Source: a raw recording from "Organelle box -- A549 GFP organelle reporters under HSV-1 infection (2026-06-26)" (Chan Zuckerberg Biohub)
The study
Live A549 human lung adenocarcinoma cells, each well carrying one GFP-tagged organelle marker, are left uninfected or infected with mCherry-tagged herpes simplex virus 1 (HSV-1) at MOI 3 and imaged on a spinning-disk confocal.

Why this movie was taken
It is one of 32 infected fields (wells B4 and C4) filmed with this marker, beside 9 uninfected fields (well A4); it was not chosen for what it shows. Fields of one well may overlap and are not independent replicates. Top left: GFP-tagged ACTB (actin cytoskeleton), a maximum projection that may not span the cells' whole depth. Top right: label-free phase, reconstructed from brightfield. Bottom left: the virus's mCherry, which fills infected cells. Bottom right: Hoechst (DNA). The last three are single planes. There are 7 frames, at 0, 3, 6, 9, 12, 15 and 18 h after virus was added; 0.352 µm per pixel. Cells can move, divide or detach unseen between frames. Fluorescence is shown at gamma 0.7 with fixed contrast; the brightest parts can saturate. Bleaching, drift and focus are not corrected.

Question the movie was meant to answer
What, if anything, changes in the actin reporter, cell shape, viral mCherry and nuclear DNA stain over 18 h after virus is added, and when?

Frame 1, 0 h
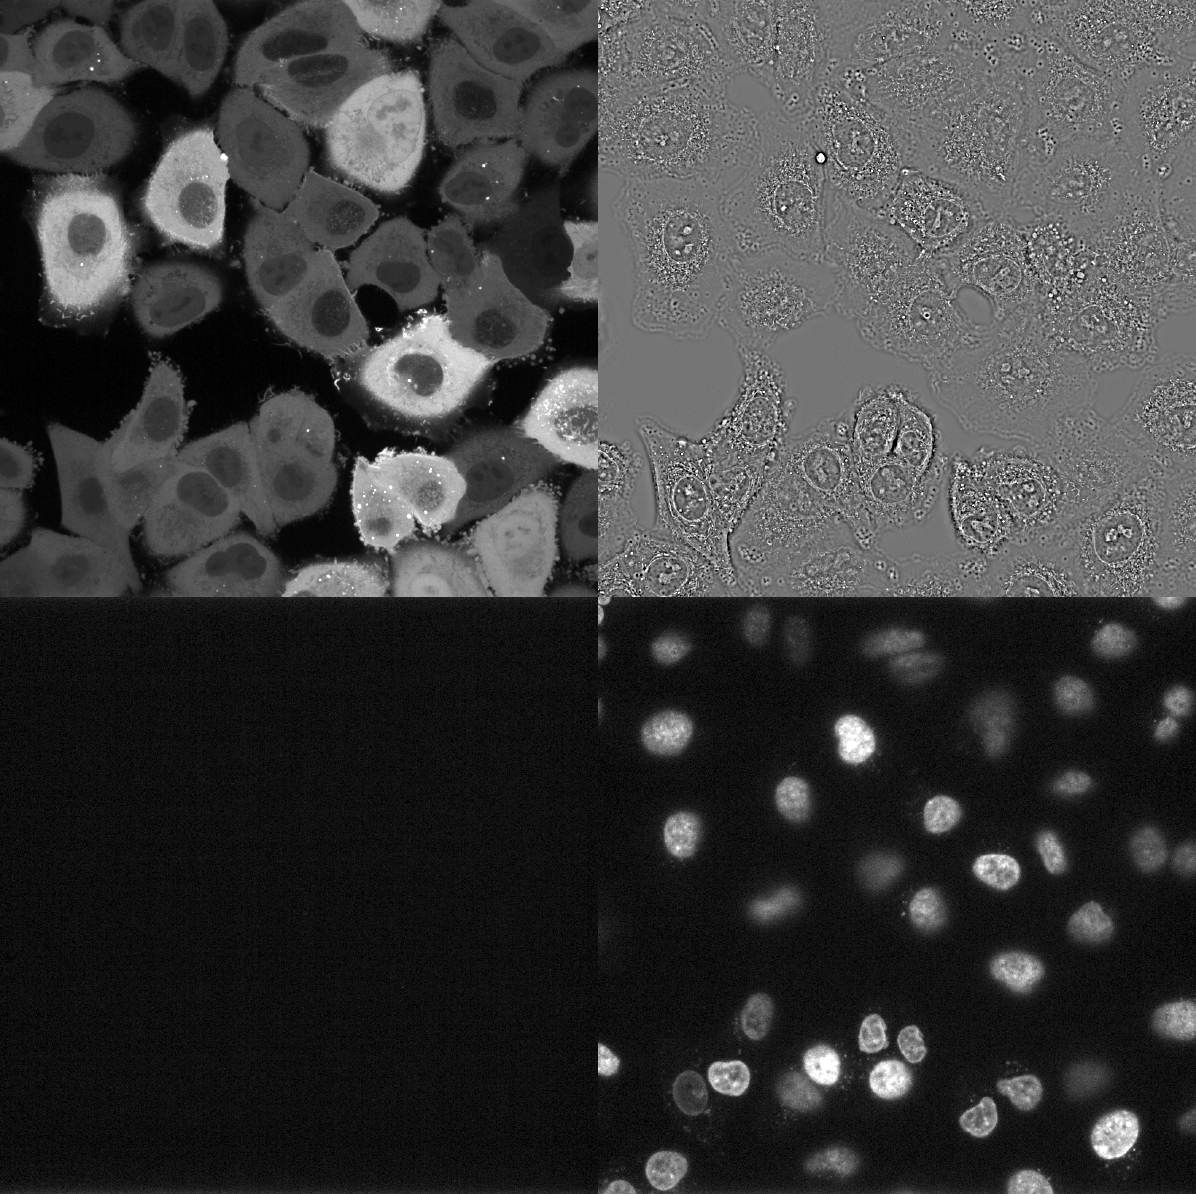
These A549 lung epithelial cells shape themselves with actin, which cycles between a soluble monomer pool and filaments that build the cortex, cell contacts and fine protrusions. GFP-ACTB reports both forms, so a diffuse glow probably reflects mostly monomer or unresolved filaments. HSV-1 is known to enter by membrane fusion, send its DNA into the nucleus, and there take over transcription and build replication compartments that push host chromatin aside. In other work, infected cells often round up and remodel their actin. The viral mCherry will show which cells are expressing viral genes, and Hoechst will show how their chromatin responds.

At 0 h the cells still look like a healthy, spread, subconfluent epithelium. GFP-ACTB fills the cytoplasm and is mostly lower in nuclei, with short spikes and small knobs along free edges, some brighter contacts and scattered puncta, but few obvious stress fibres. Its level varies greatly between neighbours, probably through unequal reporter expression, so each cell is best compared with itself. Phase shows flattened cells with granular cytoplasm and clear nucleoli. Nuclei are mostly smooth ovals with textured interphase chromatin; the dim, blurred ones may simply lie outside the single focal plane. No mCherry rises above background, as expected before viral gene expression, though this cannot tell whether virions have already attached.

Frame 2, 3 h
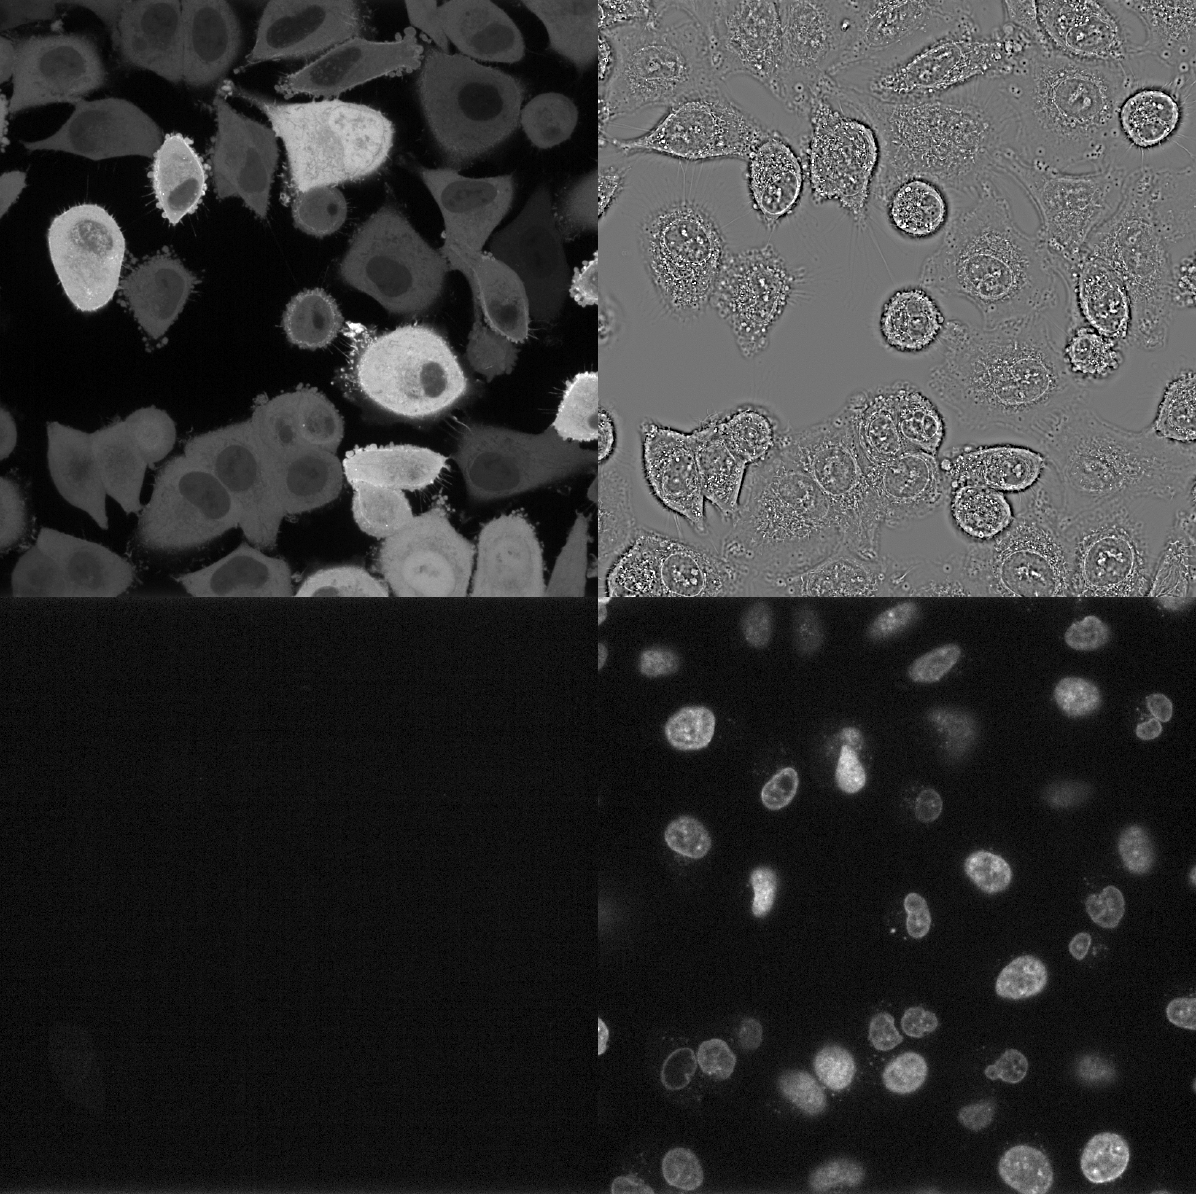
The epithelium is losing its spread shape before most cells show viral expression. Many cells have pulled in their margins and thickened, several are nearly spherical, and the area they cover falls from about 79% to 61% of the field. They leave thin, straight strands, probably retraction fibres still anchored where the edge had been, and GFP-ACTB marks crowded knobs and spikes around their rims. This suggests weakened adhesion with continued cortical contraction. The rounded cells are probably not in mitosis, since they keep interphase-like nuclei. More than half of the bright actin puncta have also disappeared, notably in the strongly expressing pair. Rounding is uneven, as broad, flat cells remain.

Uninfected wells filmed alongside do the opposite, their cells spreading further over these hours, so imaging and culture alone do not explain the retraction. It more probably follows virus entry, early viral proteins or something else in the inoculum.

mCherry is just detectable in one cell at lower left. Its nucleus has a Hoechst rim around a dark interior, compatible with chromatin pushed outward, but it was already dim and rimmed at 0 h, so infection may not be the cause. The contracted, strongly actin-expressing cell at upper left is more telling: its evenly textured nucleus has newly become a rim around a dark centre, before any mCherry is visible. Chromatin may therefore begin to move before the reporter can be seen.

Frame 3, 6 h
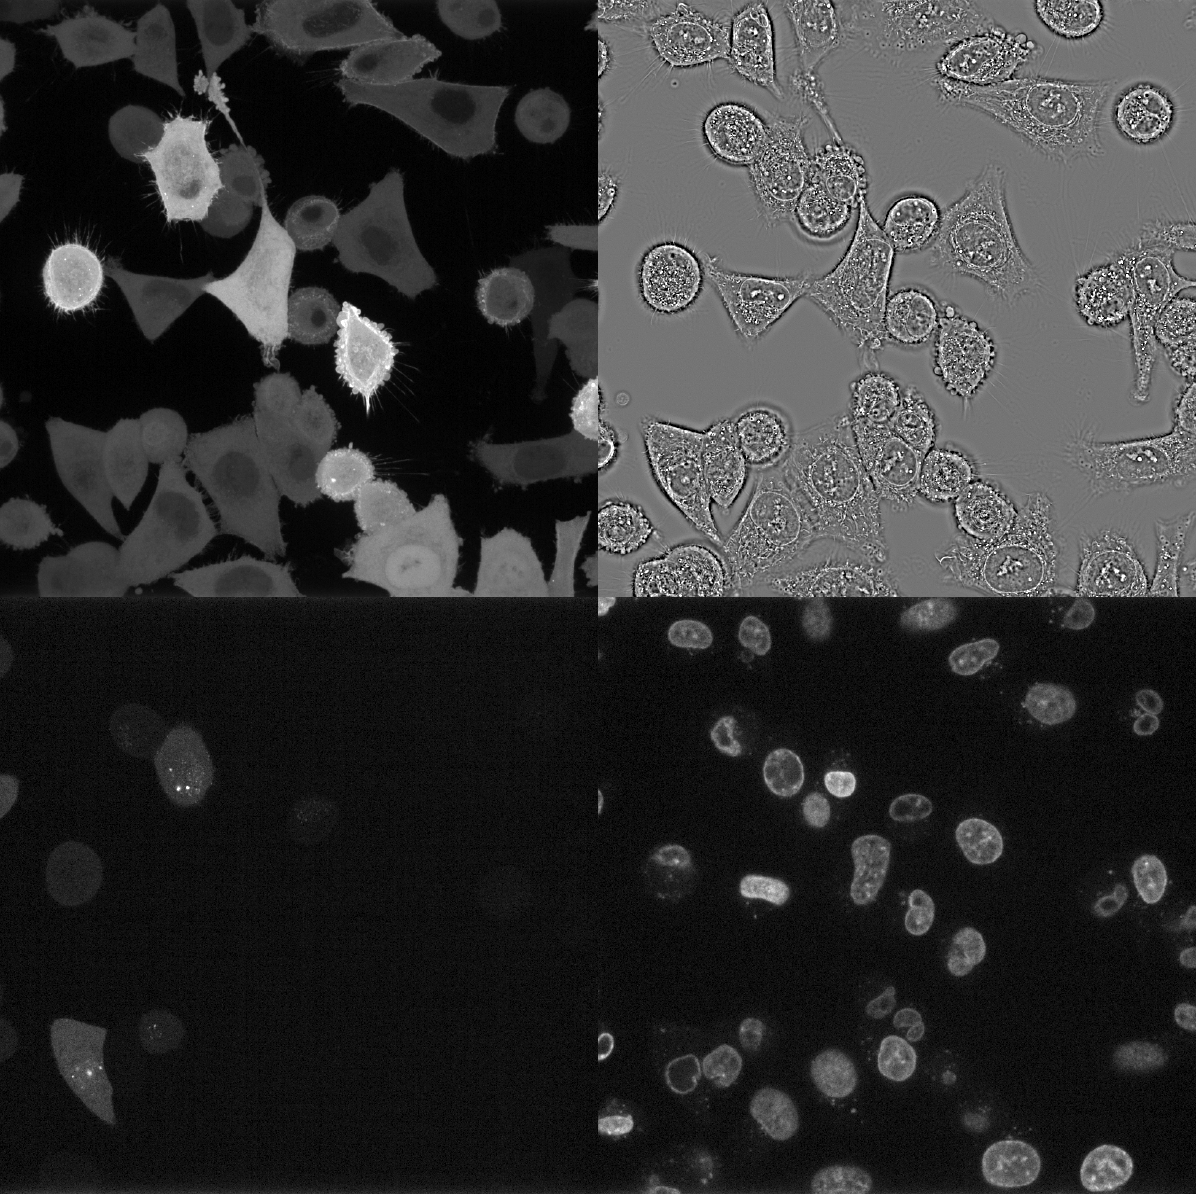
HSV-1 gene expression is now spreading through part of the population, with infected cells advancing unevenly. The cell at lower left that was barely positive at 3 h has brightened clearly, confirming infection, and several others now show mCherry. In the two brightest, and as finer clusters in three dimmer round cells, mCherry spots overlap the nuclear region, possibly sites of viral replication or assembly, or simply aggregates.

Chromatin is reorganising in several positive cells. The strongly actin-expressing upper-left cell keeps the Hoechst rim it had at 3 h and is now clearly mCherry-positive, and a few cells with only faint mCherry are rimmed too. The positive cell that rounded at the left has lost its broad oval nuclear profile, though rounding could also shift the nucleus through the focal plane.

Contraction continues across the field, with cell cover falling from about 61% to 46%. GFP-ACTB marks blebs and knobs, and fine fibres reach back to where cell bodies lay at 3 h, supporting retraction. Yet the upper-left cell has already reversed: contracted to about 430 µm² at 3 h, it is now angular and about 660 µm², with spikes instead of most of its knobs, while its viral expression rises. Some round cells still lack clear mCherry, so visible reporter and rounding are not tightly coupled.

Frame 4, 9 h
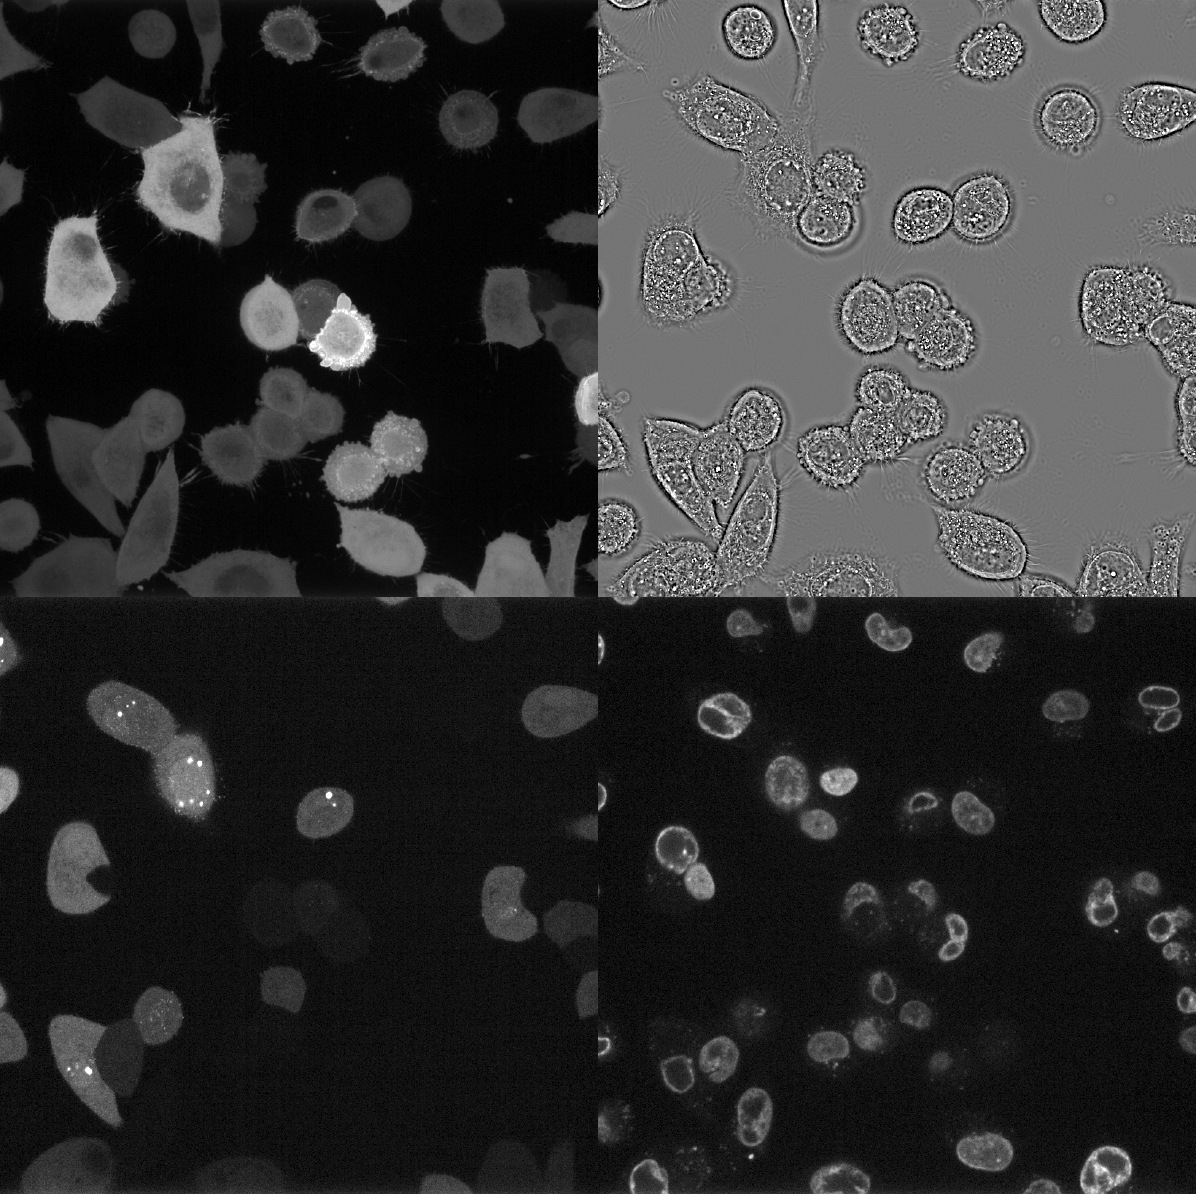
HSV-1 expression has spread and strengthened, and more infected cells have reversed their rounding. The strongly actin-expressing cell at the left, the pale cell at upper left and the blebbed cell at the right edge were spherical and faintly mCherry-positive at 6 h; they are now brighter in mCherry and broader or angular, with fewer surface knobs. The left cell grew from about 400 to 720 µm², and the spiky upper-left cell has also widened further. They probably rebuilt adhesions and relaxed cortical tension. Early rounding is therefore not simply terminal damage. It may partly be a transient response to virus entry or the inoculum; cells in the uninfected wells keep spreading over the same hours.

Other cells contracted in the same interval: several flat cells are now round, many without obvious mCherry, and GFP-ACTB still marks their blebs and retraction fibres. Many nuclei no longer stand out as dark in GFP-ACTB, as they still do in uninfected cells; in round cells, actin-rich cytoplasm projected over the nucleus could explain this.

Hoechst rims around dark interiors are more common, in about a third of measurable nuclei, some crossed by bright strands, consistent with replication compartments displacing chromatin. mCherry foci multiply in the spiky upper-left cell. The left cell's nucleus is again broad, now rimmed, so its apparent loss at 6 h was probably rounding out of focus.

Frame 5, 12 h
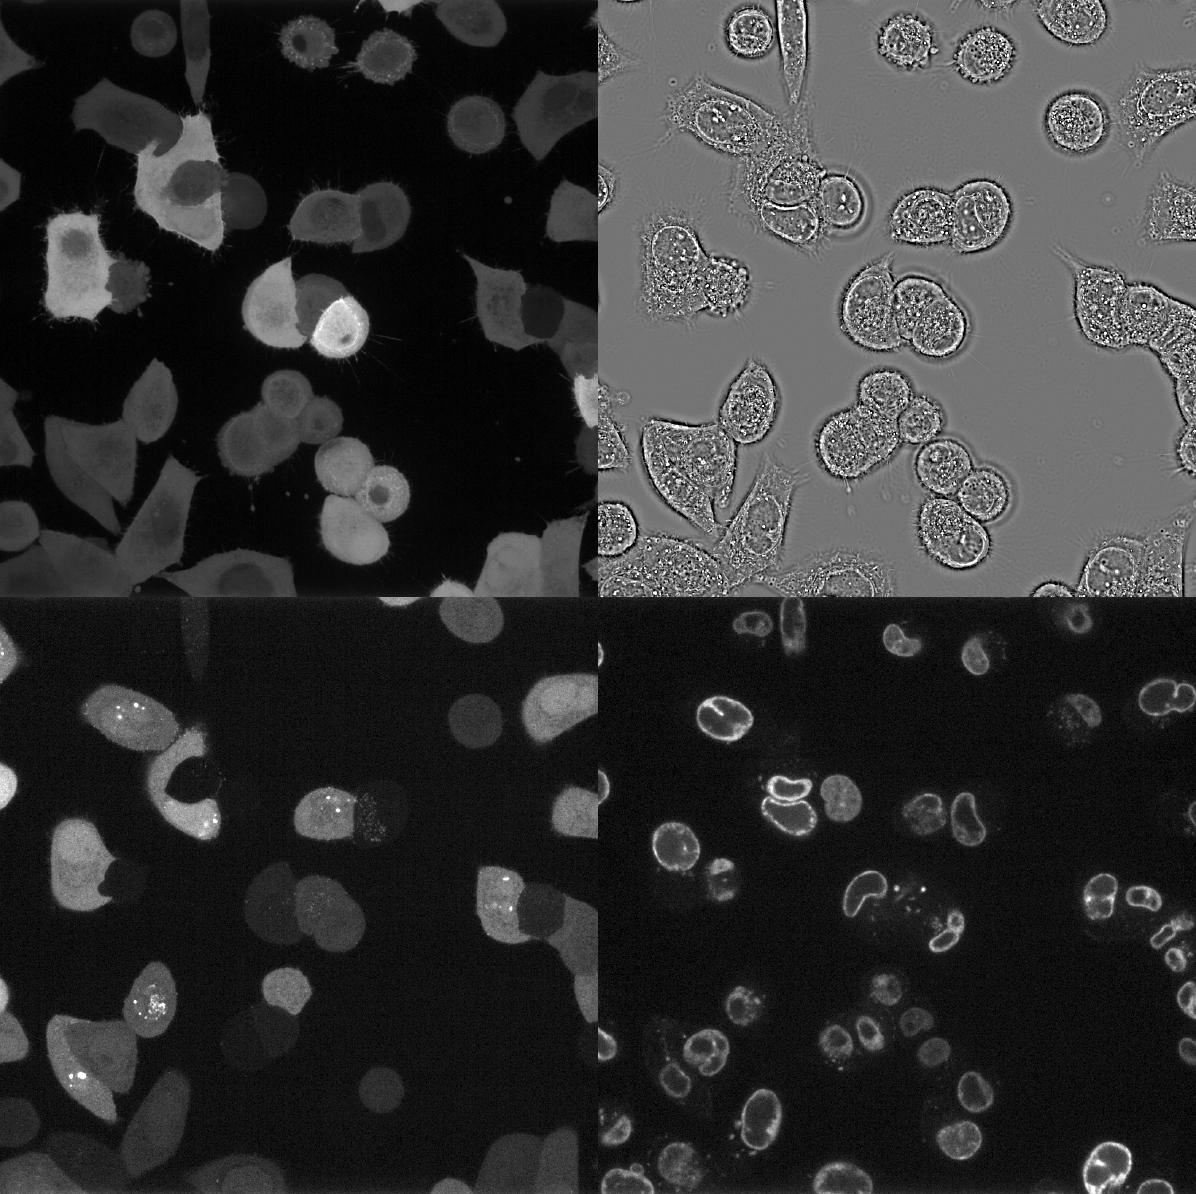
HSV-1 expression now reaches many more cells, while the surface calms in only part of the population. The three touching central cells, barely positive at 9 h, have brightened unevenly in mCherry, and faint signal appears in several others. The strongest actin expresser and the knobbly pair below it have lost most blebs and bright knobs but stay rounded, suggesting that cortical actin has settled without full respreading. The round cells at the top and the partner of the spread left cell, all with little or no mCherry, still bleb. Other infected cells, such as the formerly round one at lower left, have elongated, so recovery of shape continues in places. Overall cell cover has stopped falling.

Chromatin margination makes its largest step: nuclei with thin, sharp Hoechst rims rise from about a third to nearly two-thirds of those measurable, as expected if replication compartments are expanding. In other work, compartment growth and chromatin displacement proceed together (PMC6832731).

Cells also pack together. A dim neighbour now indents or overlies the spiky upper-left cell, whose mCherry forms a crescent around it. Sharp mCherry and GFP steps between many touching cells argue against widespread fusion. Near the centre, mCherry specks in a dim cell cluster toward its bright partner, possibly transferred virus or debris, though local production is not excluded.

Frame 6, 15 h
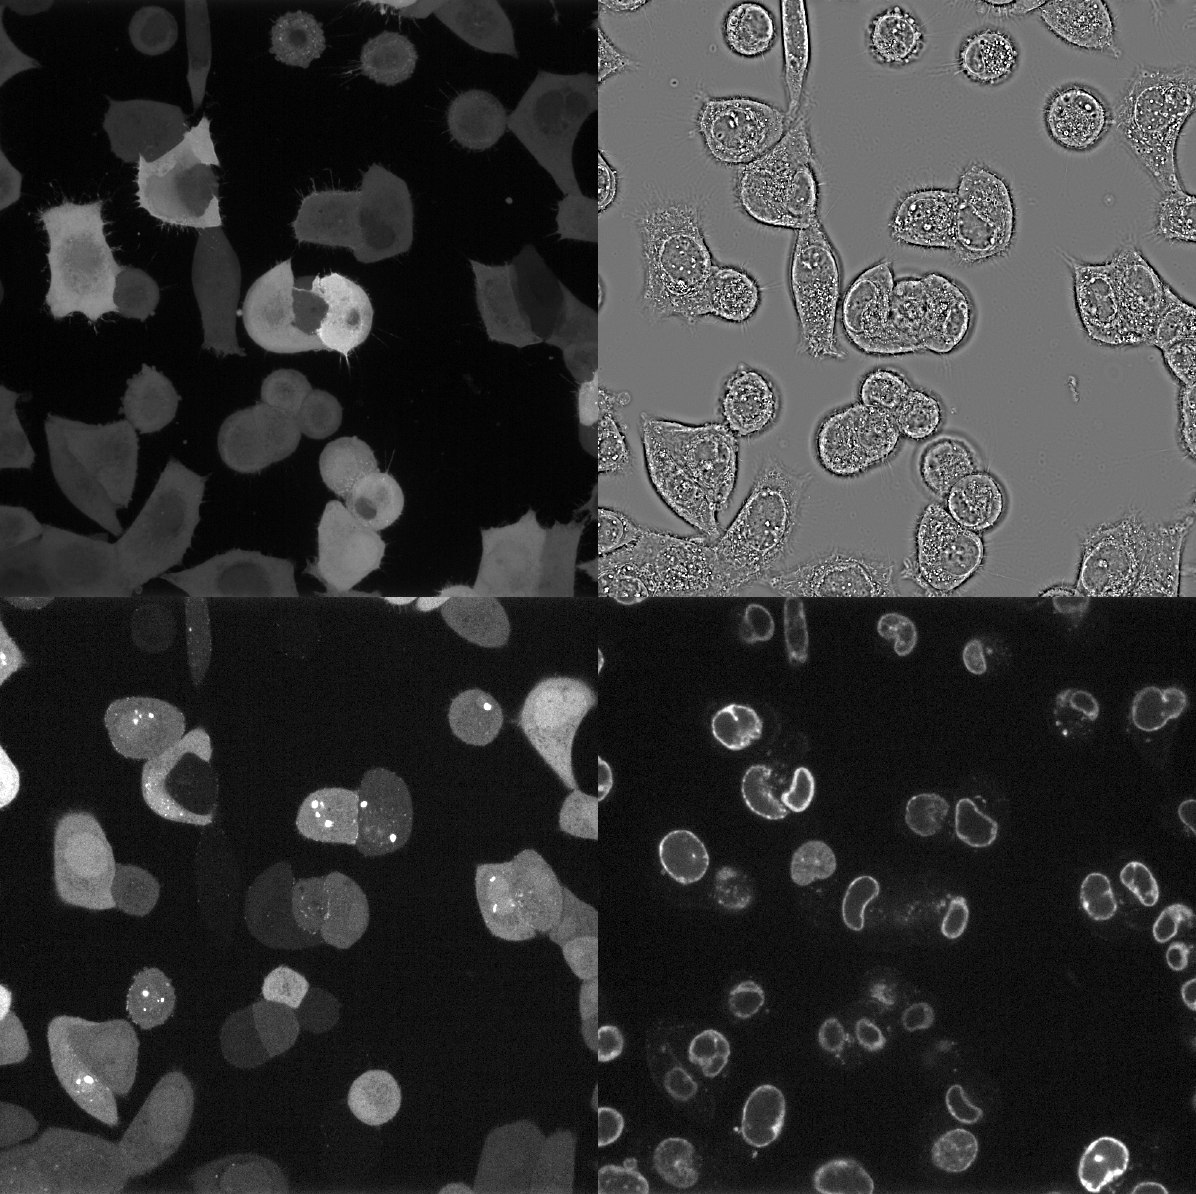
HSV-1 expression is recruiting late cells. Several round or wedged cells that were dim at 12 h now glow with mCherry, including the one squeezed into the right-hand cluster. The formerly specked central cell now has diffuse mCherry, so it is expressing the virus itself, although its specks could still have arrived from its partner. There, and in the lower-left cell, many specks have given way to fewer, larger foci, probably by coalescence or clustering.

Shape follows a separate course. The lower-left cell that had elongated is round and knobbly again, so its recovery was temporary, and the spiky upper-left cell is drawing in too. Meanwhile, a nearly mCherry-negative round cell has apparently elongated into the gap below the spiky cell, and an almost negative cell at lower centre has become angular; both keep textured chromatin without a strong rim. Respreading therefore does not require strong viral expression. The brightest actin expresser has also spread, with a jagged edge over its dim neighbour.

In the newly bright lower-centre cell, the rimmed nucleus has become a crescent, suggesting further nuclear distortion.

